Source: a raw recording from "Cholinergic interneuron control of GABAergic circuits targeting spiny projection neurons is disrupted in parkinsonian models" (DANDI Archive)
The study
Cholinergic interneurons release acetylcholine in the striatum, where it acts on GABAergic interneurons that regulate spiny projection neurons. The authors compare this circuit in healthy mice and Parkinson's disease models.

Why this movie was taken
It is one of many repeated trials imaging electrically evoked acetylcholine release in control and Parkinson's-model mice. This one is from a control male C57BL/6 mouse (mouse 1, slice 2, field 2, trial 2), in a live 280 µm sagittal slice. Two-photon imaging (920 nm) shows GRAB-ACh3.0, a membrane sensor that brightens when it binds extracellular acetylcholine. Left: fluorescence, fixed contrast. Right: dF/F against the 3 s before the pulse, from -20% (black) to +150% (white). The field is a disc 50 µm across; black corners and central dot are unscanned. The clip runs 0 to 11.46 s, 224 frames, about 0.05 s apart. One electrical pulse is logged at 4.95 s, from a bipolar electrode outside the field. Frames are smoothed in space and over 3 frames in time, so onset is slightly blurred; fine flicker is photon noise. Motion and bleaching are uncorrected. No cell type is labelled. Any drug in the bath is not given here.

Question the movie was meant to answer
Does sensor fluorescence change around a single electrical pulse, and if so when, where and for how long?

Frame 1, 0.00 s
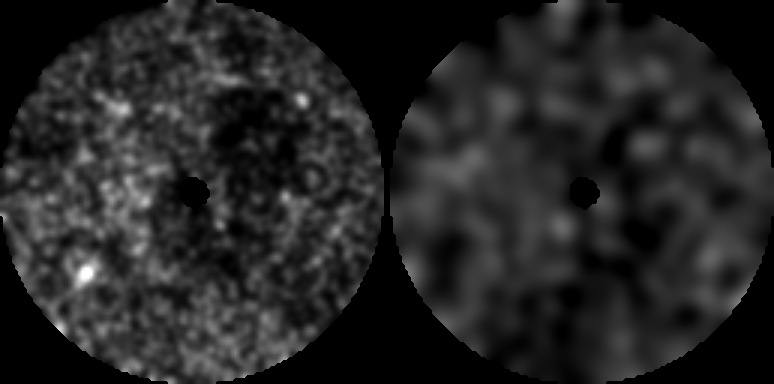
The striatal tissue is at rest about five seconds before the pulse, with the acetylcholine sensor near its baseline. Cholinergic interneurons make up only about 1% of striatal cells, but their large, branching axons are the primary source of acetylcholine [PMC11865219]. In slices, many fire spontaneously, and acetylcholinesterase rapidly breaks down what they release. Acetylcholine acts on nicotinic receptors, including those on some GABAergic interneurons and dopamine axons, and on muscarinic receptors on spiny projection neurons and cholinergic terminals.

GRAB-ACh3.0, built on a muscarinic receptor, reports acetylcholine outside the membranes that carry it, so its signal does not identify the releasing cells. Here it forms a fine-grained mesh, probably intermingled dendrites, axons and other thin processes. The large dim area beside the field's centre is probably one or more cell bodies, whose interiors lack membrane sensor, although a vessel or poorly expressing tissue is possible.

dF/F is patchy, as photon noise would make it, but averages about 6% above the later reference period. That small offset could be sensor not yet faded by scanning or slightly higher acetylcholine, and one frame cannot say which. Baseline does not mean zero acetylcholine, because tonic release may be included in the reference. The pulse will test how synchronously recruited axons raise acetylcholine and how quickly the tissue clears it.

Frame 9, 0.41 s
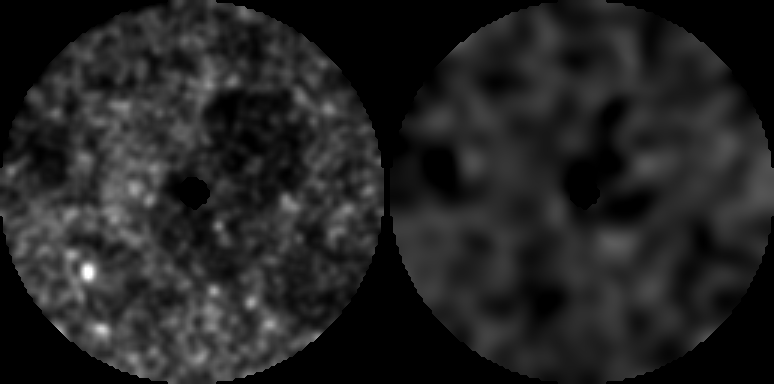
Extracellular acetylcholine shows no detectable rise over these 0.4 s. The whole field sits about 5% above the later reference, a small offset shared by all the tissue rather than a local event. The patches of slightly higher and lower dF/F reshuffle from frame to frame without spreading or persisting together, so they do not mark release sites. If cholinergic interneurons are firing here, their release is probably too sparse, too asynchronous or too quickly hydrolysed by acetylcholinesterase to rise above the noise. A steady tonic level would be hidden in the reference.

The sensor-poor regions beside the field's centre keep their place and outline, which supports lasting anatomy, such as cell bodies, rather than local dips in acetylcholine. Some of the deepest dF/F dips fall there because a small baseline exaggerates photon noise. The compact bright spot also stays put without a sustained rise; it could be a sensor-rich process, a sensor aggregate or autofluorescent lipofuscin.

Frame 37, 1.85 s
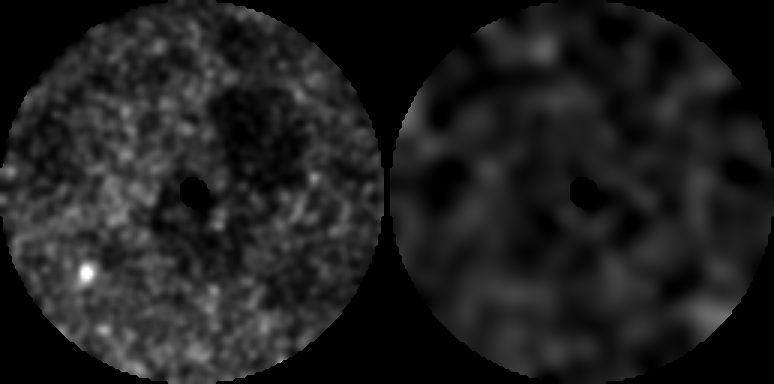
Extracellular acetylcholine shows no field-wide or lasting local rise over this 1.4 s. Cholinergic interneurons are autonomous pacemakers that typically fire several spikes per second [PMC11865219], so any active cells supplying this field would probably have fired during the interval. If they did, their uncoordinated release did not add up to a visible transient. Silent local axons, or brief release too small to exceed photon noise, would look the same.

Sensor fluorescence instead drifts down by about 5%, reaching the reference level by roughly 1.5 s. A similar early fade occurs in other control trials, so it is probably bleaching or settling of the sensor under the scanning laser. A slow fall in tonic acetylcholine would look alike and cannot be excluded. A patch at the field's edge brightens near the end, but that margin was dark shortly before and the rise stays confined there, so it is weak evidence for release. The sensor-poor regions keep their outlines, so the same tissue remains in focus ahead of the pulse.

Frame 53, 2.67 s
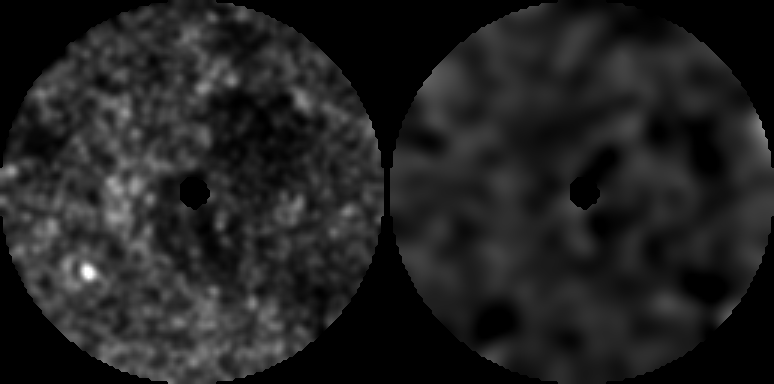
Extracellular acetylcholine remains at its resting level, with no coherent rise across the neuropil in this 0.8 s. The patch at the field's edge noted at 1.85 s has gone by 2.00 s, and the brief streaks near 2.52 s likewise fail to persist. Events confined to one place and so few frames cannot be told from photon noise, particularly at the margin of the scanned field, so they are poor evidence for local release.

From about 1.95 s, these frames belong to the reference window, so an average dF/F near zero is partly built in. The more useful evidence is that no part of the tissue departs from that average for several frames together. Spontaneous release by cholinergic interneurons could still be contributing a steady tone, or transients too small to resolve. The sensor-poor, probably somatic, regions hold their positions, so the tissue is still stable before the pulse.

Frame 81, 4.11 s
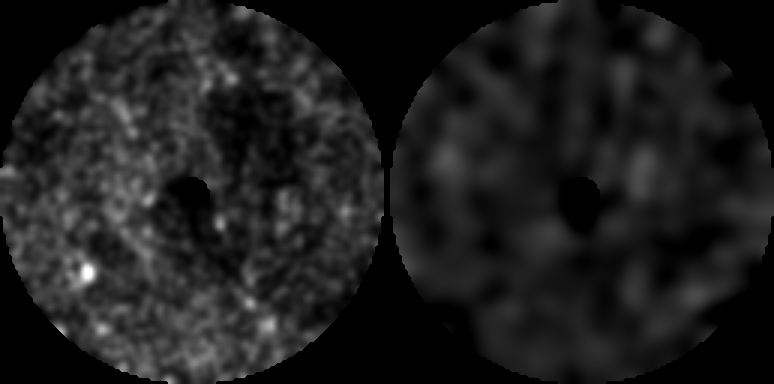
Extracellular acetylcholine remains at its resting level through 4.11 s, about 0.8 s before the pulse, with no rise shared across the neuropil or sustained at one site. The strongest local brightening, beside the field's centre at 3.85 s, is absent at 3.65 s and gone by 4.11 s. It lies in sensor-poor tissue, where few photons exaggerate dF/F, so it is better explained by noise than by release from a cholinergic axon. The darker centre at 4.11 s likewise borders the unscanned spot, so it is not evidence of falling acetylcholine or a changing cell.

The large sensor-poor regions and several small bright points, including one near the centre, recur in the same places, so these points are probably real sensor-rich membrane or autofluorescent granules, and the focal plane is roughly stable. Any spontaneous release is still too small or unsynchronized to detect, leaving a quiet baseline against which to judge the evoked response.

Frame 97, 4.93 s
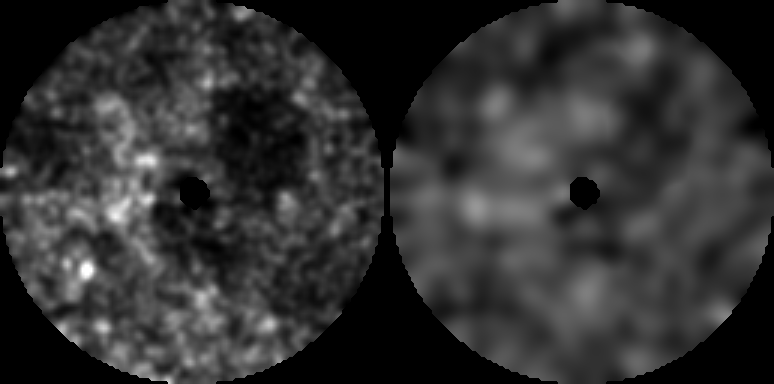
Acetylcholine has begun to rise across the neuropil, the first field-wide change in the movie. dF/F was still flat at 4.78 s and averages about 23% at 4.93 s, with roughly 45% in the sensor-rich mesh beside the centre. The 4.95 s pulse probably fell while this frame was being scanned, and smoothing also mixes in the next frame, so the rise does not truly precede the pulse.

The pulse probably fired many cholinergic axons together, opening calcium channels in their varicosities and releasing vesicles faster than acetylcholinesterase could clear them. Such speed favours direct axonal excitation over slower synaptic recruitment, though this timing cannot settle it.

Tissue near the centre has risen further than tissue near the rim. Other control trials show the same order, so it probably reflects the centre being scanned later within the frame rather than acetylcholine spreading outward. The large sensor-poor, probably somatic, area stays dark in raw fluorescence, which argues against a uniform electrical artifact. Later frames must show whether the rise persists.

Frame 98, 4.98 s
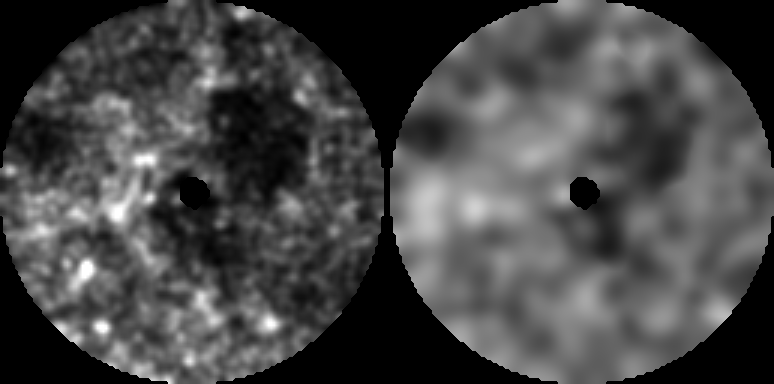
Acetylcholine's rise continues across the neuropil. Typical dF/F goes from about 23% to roughly 50% and approaches 100% or more in the brightest patches. Many cholinergic varicosities probably released together, for all parts of the neuropil brighten and the rim has now nearly caught up with the centre. Action potentials would cross 50 µm in well under one frame, so any spread along axons would be missed. The continued climb may also reflect the sensor's own rise, put at about 90-105 ms in slices [PMC9363114], and smoothing stretches it further.

The sensor-poor, probably somatic, regions beside the centre now stand out as weak responders. The largest gains only about a sixth as much fluorescence as the average tissue, whereas an added light artifact would brighten every region equally, so this supports a true sensor response. It does not show that acetylcholine is absent around those cells. The strongest response now includes neuropil near one edge, at close to 90%, as well as the mesh beside the centre. Neighbouring frames share smoothed data, so these are not yet established as release hotspots.

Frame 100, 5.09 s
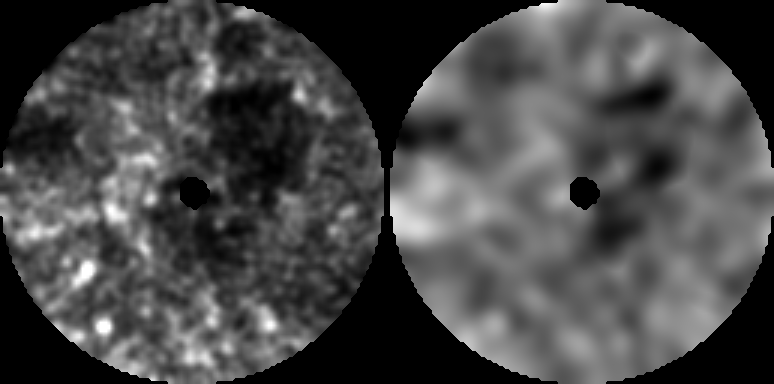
The acetylcholine signal has peaked and begun to fall within about 0.15 s of the pulse. Mean dF/F reaches about 57% at 5.04 s and has already slipped to about 49% at 5.09 s, so there is no sustained plateau. A single volley of release is probably over by now, since vesicle fusion after one action potential usually lasts only milliseconds. Acetylcholinesterase is probably already removing the transmitter, while slower unbinding keeps GRAB-ACh3.0 bright.

Neuropil near one edge responds most, at about 107% at the peak and 88% at 5.09 s, although its resting brightness is only slightly above average. The 5.09 s frame shares no smoothed data with 4.93 s, so a regional difference is now better supported, although its finer patches keep shifting. Two small bright points nearly double, as sensor-rich membrane should.

The sensor-poor, probably somatic, regions still average a weak rise of roughly 20%, with only scattered spots at or below baseline, where low photon counts make dF/F unreliable. The tissue also shifts by about 0.3 µm at the pulse, too little to explain the strong edge response.

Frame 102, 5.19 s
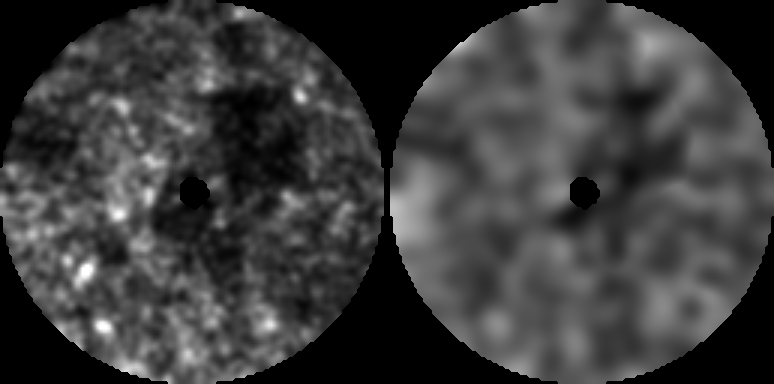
Acetylcholine's sensor signal falls rapidly about 0.25 s after the pulse, so removal outpaces any remaining release. Mean neuropil dF/F drops from about 49% at 5.09 s through 41% at 5.14 s to about 35% at 5.19 s. The fall is field-wide with no retreating front, as expected if acetylcholinesterase throughout the neuropil hydrolyses the transmitter locally, helped by diffusion. In other striatal slices, a drug that inhibits this enzyme prolonged GRAB-ACh3.0 signals without changing their peak after one pulse [PMC13449880]. The sensor's own unbinding still filters this decline, so free acetylcholine probably fell earlier and faster.

Bleaching is an unlikely cause, because the slow fade before the pulse was well under 1% per second from about 1.5 s onward, and the bright points stay in view, arguing against a large focus shift. The neuropil at one edge fades too but remains the strongest responder, at about 54%, which supports a regional difference.

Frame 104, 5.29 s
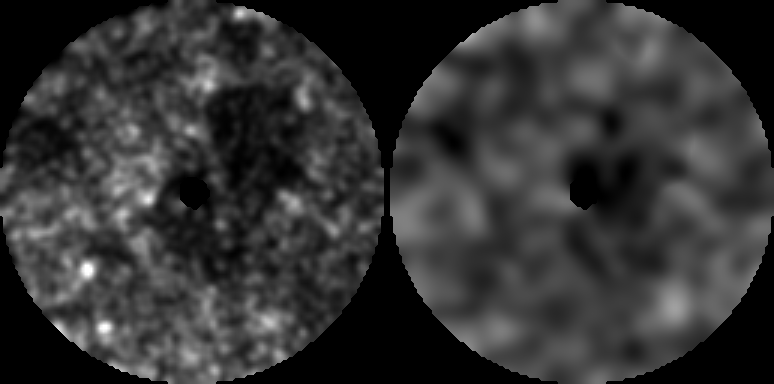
Acetylcholine's sensor signal keeps falling across the neuropil, and with no second rise there is no sign of renewed release about 0.35 s after the pulse. Mean dF/F drops from about 35% at 5.19 s to roughly 24% at 5.29 s, still above baseline. The loss is smaller than over the preceding 0.1 s, as expected if clearance and sensor unbinding slow in proportion to what remains. The decline so far fits a time constant of roughly a quarter of a second. Acetylcholinesterase is probably still the main sink. Muscarinic autoreceptors could also restrain further release from cholinergic terminals, but this movie does not test that.

The strongly responding neuropil at one edge falls from about 54% to 38%, still about 1.6 times the field average, so its excess shrinks roughly in step with everything else. Single patches elsewhere briefly match it, as noise can. The deep dips around the centre lie in sensor-poor, probably somatic, tissue or beside the unscanned spot, so they do not show acetylcholine falling below its resting level.

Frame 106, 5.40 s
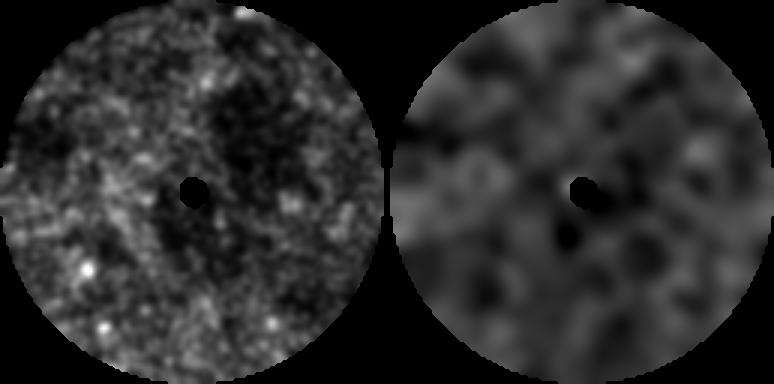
Acetylcholine's sensor signal keeps sinking toward its resting level about 0.45 s after the pulse. Mean neuropil dF/F falls from roughly 24% to about 15%, around a quarter of its peak. Clearance is field-wide and slows in proportion to what is left, probably set by acetylcholinesterase, diffusion and GRAB-ACh3.0's own unbinding. In other striatal work, nicotinic receptors drive fast GABA release onto spiny projection neurons, whereas muscarinic effects took about 400 ms to appear when cholinergic interneurons were silenced [PMC9142149]. The fast nicotinic phase may therefore already be over, although no interneuron activity is visible here.

The patch brightest at 5.29 s fades by 5.34 s and is lost by 5.40 s, so it is not evidence of delayed release. The neuropil at one edge still averages about 31%, twice the field and well beyond its own resting noise, so stronger release or slower clearance there remains possible. Rounded dips near the centre fall in or beside sensor-poor, probably somatic, tissue, so they are unlikely to mark faster local breakdown.

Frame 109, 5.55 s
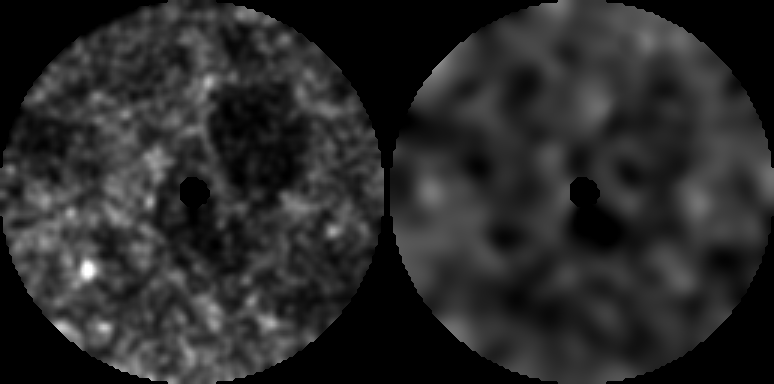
The acetylcholine signal now declines only slowly, about 0.6 s after the pulse. Mean neuropil dF/F slips from about 15% at 5.40 s to roughly 11% at 5.55 s and is nearly flat over the last 0.1 s, while still clearly above the field-average noise of about 1%. Most evoked acetylcholine has probably been hydrolysed already. The residue could reflect slow sensor unbinding or lingering low-level transmitter, and these frames cannot separate them. No renewed field-wide rise appears, so there is no sign of a synchronized second round of release.

The strongly responding neuropil at one edge still averages about 26-32%, more than twice the field, so its difference outlasts the peak and early decay. Denser release, slower clearance or a local sensor difference could sustain it. The dip beside the centre widens by 5.50 s and persists at 5.55 s, but it lies in sensor-poor, probably somatic, tissue, and these smoothed frames share data. A slight tissue shift or photon noise explains the dip better than acetylcholine falling below rest.

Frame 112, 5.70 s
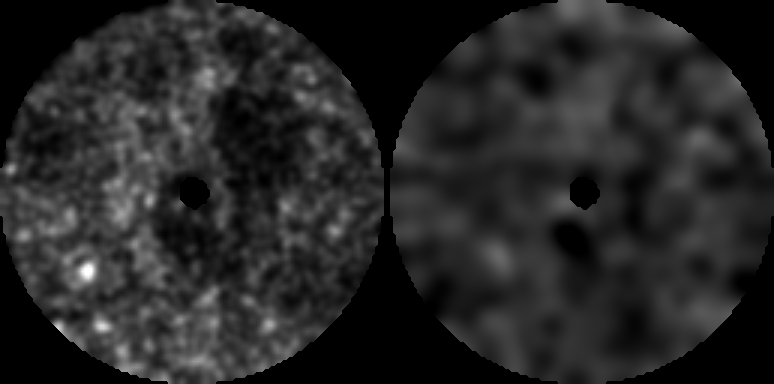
Acetylcholine's sensor signal is approaching its resting level about 0.75 s after the pulse. Mean neuropil dF/F eases from about 11% to 8%, so a slow tail of roughly one seventh of the peak remains. The bulk of the response was over within about half a second, and free acetylcholine was probably elevated more briefly still, because the sensor's unbinding outlasts it. Muscarinic signalling in spiny projection neurons, which works through G proteins, could continue after the transmitter has gone, but this sensor would not show it.

The neuropil as a whole does not dip below baseline. In other work, cholinergic interneurons can pause after synchronous activation; any such pause here lowers acetylcholine too little to detect, or is masked by the sensor's residual signal. The neuropil at one edge falls to about 11% and no longer stands out from the field.

The dip beside the centre nearly fills at 5.60 s, then returns slightly displaced within sensor-poor tissue, which strengthens the case for photon noise or slight tissue movement over local breakdown.

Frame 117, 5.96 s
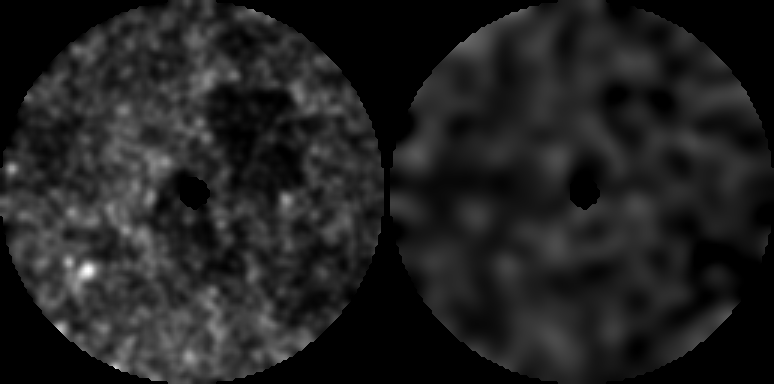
Acetylcholine's sensor signal is now close to its resting level, about 1 s after the pulse. Mean neuropil dF/F eases steadily from about 8% to 1-2%, and no field-wide rise returns. The tail therefore lasts about a second, several times longer than the initial fall, although sensor unbinding may account for much of it. The evoked transmitter has probably been cleared, and any resumed tonic release by cholinergic interneurons is again hidden in the reference. Neuropil at the edge that responded most strongly has also returned to baseline.

The dip beside the centre persists through 5.81 s but fills by 5.86 s, while new dips appear elsewhere, including near the edge at 5.96 s. This shifting pattern does not suggest a fixed site of acetylcholine breakdown. The large sensor-poor, probably somatic, region also gains a sharper, more angular outline as a bright point near the margin fades, so slight tissue movement or a focus shift may contribute alongside photon noise.

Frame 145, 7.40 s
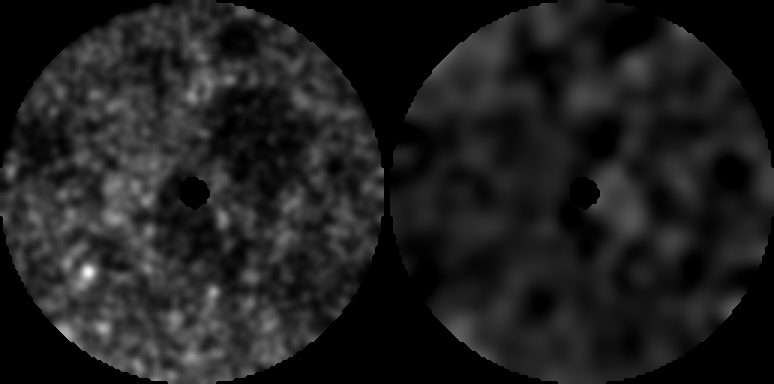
Extracellular acetylcholine stays near its resting level from about 1 to 2.45 s after the pulse. A last ripple of about 4% near 6.1 s is gone by 6.2 s, after which neuropil dF/F fluctuates around zero with no second field-wide rise. The single pulse therefore produced one transient and no detectable later wave of release. In other work, cholinergic interneurons can pause and then fire a rebound after synchronous activation. A rebound as synchronous as the evoked volley should show here, but a weak or scattered return of tonic firing would stay hidden in the noise.

The tissue beside the centre brightens at 6.68 s, only partly at 6.94 s, and is at or below baseline by 7.14 s. It borders both the unscanned spot and sensor-poor tissue, so photon noise is likelier than local release. The large sensor-poor, probably somatic, region has lost the angular outline noted at 5.96 s, so that was probably noise or a passing shift. Resting brightness is only about 1% below the reference, so bleaching still need not explain the earlier decay.

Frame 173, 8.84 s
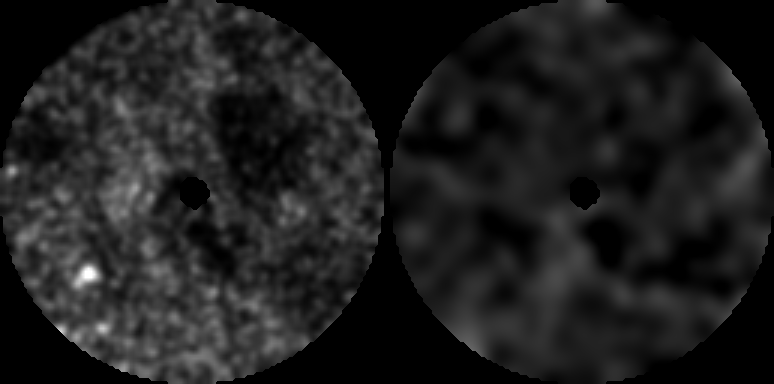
Extracellular acetylcholine stays near its resting level from about 2.45 to 3.9 s after the pulse. Neuropil dF/F hovers around zero with no field-wide rise, which extends the case against a synchronous late rebound. Ongoing tonic release by cholinergic interneurons would remain hidden if it had returned to its pre-pulse level.

The patch beside the centre at 7.40 s is gone by 7.66 s, which again favours noise. Neuropil beyond the large sensor-poor region brightens in nearly the same area at 7.66, 8.12 and 8.58 s, but not at 7.86, 8.38 or 8.84 s. Intermittent spontaneous release from a local axon could do this, but the patches are slightly displaced and no stronger than flicker elsewhere, so chance is likelier.

The sensor-poor, probably somatic, regions and the brightest point keep their places, so the same tissue remains in view and a lasting focus shift does not explain the return to baseline.

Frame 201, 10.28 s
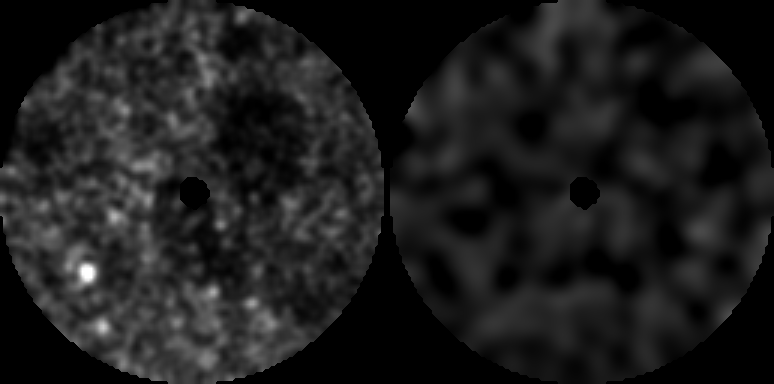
Extracellular acetylcholine remains near its resting level from about 3.9 to 5.3 s after the pulse, with no field-wide rise. Mean dF/F has drifted to about 2-3% below the reference. This continues a slow, steady fade of under half a percent per second that began before the pulse, so bleaching explains it better than a pause in acetylcholine release. The single volley therefore left no detectable lasting change in acetylcholine tone. This does not show that the terminals have fully recovered: vesicle supply and autoreceptor inhibition could still differ from rest, and only a second pulse would test that.

Neuropil toward the edge, beyond the large sensor-poor region, is slightly bright at 9.10, 9.56 and 9.82 s, but the patches shift position and are weak by 10.28 s. A band beside the centre at 9.30 s has likewise gone by 9.56 s. Small spontaneous release events are possible, but photon noise remains likelier. The sensor-poor, probably somatic, regions and the brightest point stay in place, so the quiet trace still comes from the same tissue.

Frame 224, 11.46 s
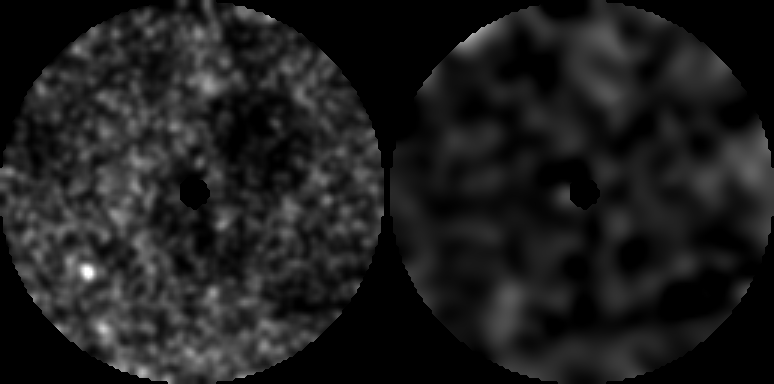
Extracellular acetylcholine stays near its resting level until the recording ends, about 6.5 s after the pulse, with no field-wide rise. Neuropil beside the centre brightens at 10.69 s, and a weaker band lies nearer the edge at 10.89 s, but both are gone by 11.05 s. A small spontaneous release from a local cholinergic axon could look like this. One brief, shifting patch cannot be told from photon noise, nor can the edge patches at 11.46 s, where the final frame probably has less temporal smoothing.

Overall, the pulse evoked one acetylcholine transient across the neuropil. It peaked within about 0.1 s, fell to roughly a quarter of its peak by 0.45 s, and reached baseline after a slower tail by about 1-1.3 s. Synchronous axonal release followed by acetylcholinesterase-driven clearance probably explains it, with sensor kinetics stretching the decay. The sensor-poor, probably somatic, regions stay within about 0.3 µm of their places, so lasting tissue movement does not explain the return to rest.

